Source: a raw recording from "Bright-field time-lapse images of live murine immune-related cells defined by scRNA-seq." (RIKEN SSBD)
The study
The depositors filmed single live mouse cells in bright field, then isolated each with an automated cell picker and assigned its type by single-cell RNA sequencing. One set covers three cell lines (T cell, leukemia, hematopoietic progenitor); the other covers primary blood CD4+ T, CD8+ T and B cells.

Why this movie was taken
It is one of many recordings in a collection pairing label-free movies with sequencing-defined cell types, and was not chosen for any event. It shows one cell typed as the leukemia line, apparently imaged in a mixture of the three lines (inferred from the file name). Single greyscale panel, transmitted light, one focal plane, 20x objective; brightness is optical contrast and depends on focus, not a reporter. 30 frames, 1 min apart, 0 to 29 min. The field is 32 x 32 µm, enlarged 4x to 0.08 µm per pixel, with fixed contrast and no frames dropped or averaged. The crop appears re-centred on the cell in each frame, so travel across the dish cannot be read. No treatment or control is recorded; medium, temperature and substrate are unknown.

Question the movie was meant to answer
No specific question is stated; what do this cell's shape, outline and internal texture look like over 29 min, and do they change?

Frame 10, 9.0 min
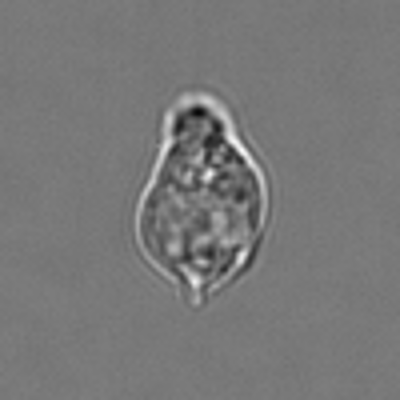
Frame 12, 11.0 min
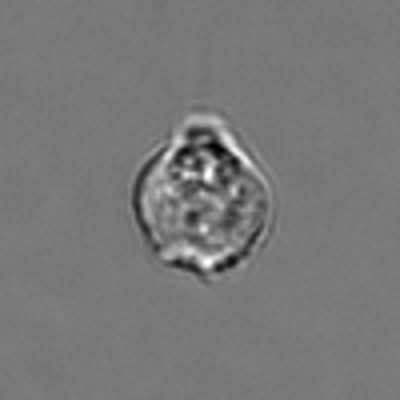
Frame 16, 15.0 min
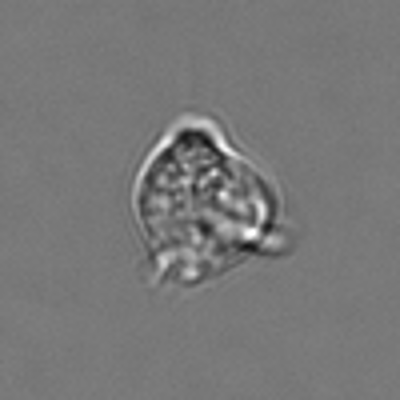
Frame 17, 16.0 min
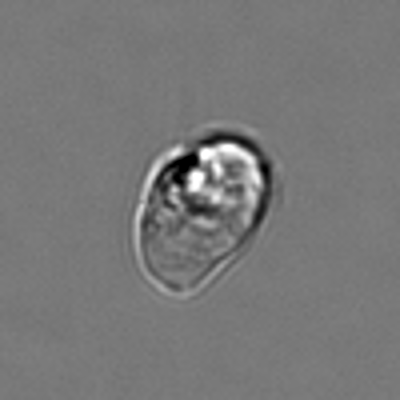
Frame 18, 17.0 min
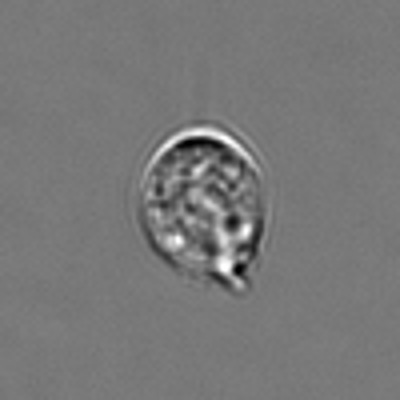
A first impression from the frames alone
Cell stalls for 20 min with its rear joined to a faint strand, as if held by an unreleased tether. Seen: the streak appears behind the knob at about 9-10 min, when the fast shift ends. It lies over ground just crossed and keeps nearly one line while the body rounds, swings, slips back (16 min) and pulls away then partly recoils (22-25 min). The cone turns concave and runs into the streak at 23 min, and the streak bends or fades when the body swings (20-21, 27-29 min). Known: crawling cells can leave retraction fibres, and leukocytes can form membrane tethers. Inference: a rear that failed to detach stops the cell although the front keeps ruffling. Failed front adhesion could stop it equally well, and the streak could be a bystander.

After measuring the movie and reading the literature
Pausing leukemia cell leaves a strand behind
In one of one such cell, a mouse leukemia cell dashed about 16 µm in three minutes, left a thin strand fixed to the dish and then paused at its end for 20 minutes, but it had been just as slow before the dash and no test shows that the strand holds it.

What this movie cannot give comes first: nobody cut the strand and it never released, so cause is untested, and the indirect tests went against it or were neutral. All of this is one cell.

The cell crawls front-first with an organelle-rich rear. Its travel, hidden because the crop follows it, can be recovered by registering the faint background; in another movie a masked-out speck holds to half a pixel under the same method. The cell dithers for six minutes (1.36 µm per minute, net 2.4 µm), dashes 16 µm in three minutes, then dithers for 20 (1.17 µm per minute, net 2.4 µm).

The strand is real. It appears at 9 min, above noise in most later frames, and in dish coordinates stays on one line to within 0.3 µm along its middle, with a nearly fixed bend further out. Ground the cell had not yet crossed was blank there earlier. Cropping, enlargement or re-centring would not make a curved line that is fixed to the dish and absent before the cell passes. It was most likely laid by the cell; that it is a membrane strand or retraction fibre is inferred. None was found in 5 of 5 other movies, though a test with synthetic strands shows that faint ones could be missed.

Some signs suggest that the rear is joined to it. The rear tip varies 0.33 µm sideways, leaving out the slip at 16 min, while the front ranges over 2.3 µm. After that single slip the tip re-forms on the strand. When the cell pulls ahead at 23-24 min the rear sharpens, more strand is exposed in line, and the cell partly falls back.

Against a brake: the pause is no slower, and the outline no better pinned, than in the first six minutes when no strand was seen. Over the 20 minutes the steadiest outline point lies on the flank, 0.50 µm, against 1.00 µm on the strand line. Another leukemia cell stays in place with no strand. Returns are no stronger than in shuffled walks, a weak test. The bend does not straighten at greatest advance, and strand contrast ignores cell position.

The simplest account is an intermittently moving cell that drew out a fibre during a fast bout and then paused. The record does not mention it. Rear tethers and failed tail release are well described in leukocytes, nearest in PMC13694715 (also). This is a new case of a known kind. Many cells followed through strand cutting or release would decide.

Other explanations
1. Intermittent walking with the strand as bystander: favoured for the pause, about 55%. For: pre-dash mobility and pinning equal to post-dash, stationary strandless cell. Against: sideways steadiness of the tip, one return to the strand after f17.
2. Front adhesion failure: about 25%, compatible with 1. For: the front ruffles throughout; f17 looks rounded. Against: advances at f24-25.
3. Pre-existing dish fibre or scratch: about 10%. Against: rows 84-100 blank beforehand. For: one frame-1 score of -1.32 on rows 74-84 (null minimum -1.10), isolated and near the halo; most of those rows were under the cell, so not fully excluded.
4. Camera, lens, crop or processing artefact: under 3%. Against: fixed in dish and not crop frame, curved, absent earlier. Background gain is constant, 0.94-1.07, but may not track dish focus.
5. Debris thread dragged by the cell: about 5%. Against: it does not travel with the cell.

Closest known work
Nearest opened: PMC13694715: GPR84/Tre1-deficient neutrophils and hemocytes keep elongated tails or tethers on vessel walls and detach late; 35% of wild-type neutrophils with tethers also had ones of about 10 µm or more. Same: rear tether on a crawling leukocyte. Differs: in vivo, mutants; here an untreated line in a dish, with a compact body. Left as new: only one label-free example in a mouse leukemia line, with its path recovered; no new mechanism.
PMC3808352 (opened): filamin-A-null neutrophils retract the uropod poorly and move slowly. Differs: bodies more than double in length.
PMC10431918 (opened): CD31 loss gives long uropods and delayed detachment; differs likewise.
PMC4928115 (opened): rolling neutrophils form 2-30 µm tethers and jump when one breaks. Differs: flow; load shown there, not here.
PMC3656870 (opened): anchored tethers proposed as units of monocyte arrest, AFM; not crawling.
PMC8184920 (opened): Lamtor1 loss impairs uropod retraction of dendritic cells in 3D gels.
PMC11473597, PMC9786993 (not opened; abstracts): retraction fibres left behind migrating cells, the same kind of object.

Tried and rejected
Crop or camera artefact: rejected. Pre-existing fibre: disfavoured, not fully excluded. Swinging strand: mostly a crop effect. Spring-like return: not distinguishable from shuffled walks; weak with 20 points, and jitter biases slopes negative. Strand contrast as tension gauge: no relation. Strand base as the steadiest outline point: no over f10-30, yes in only 3 of 15 short windows. Sideways tip pinning is biased: 'rear' was defined as the topmost point, and tip and front move together somewhat (r 0.51). Scan misses faint strands and main f19-26, where mask and strand merge. Other4 speck tracking failed. Rear widths in f21 and f23 include the strand.

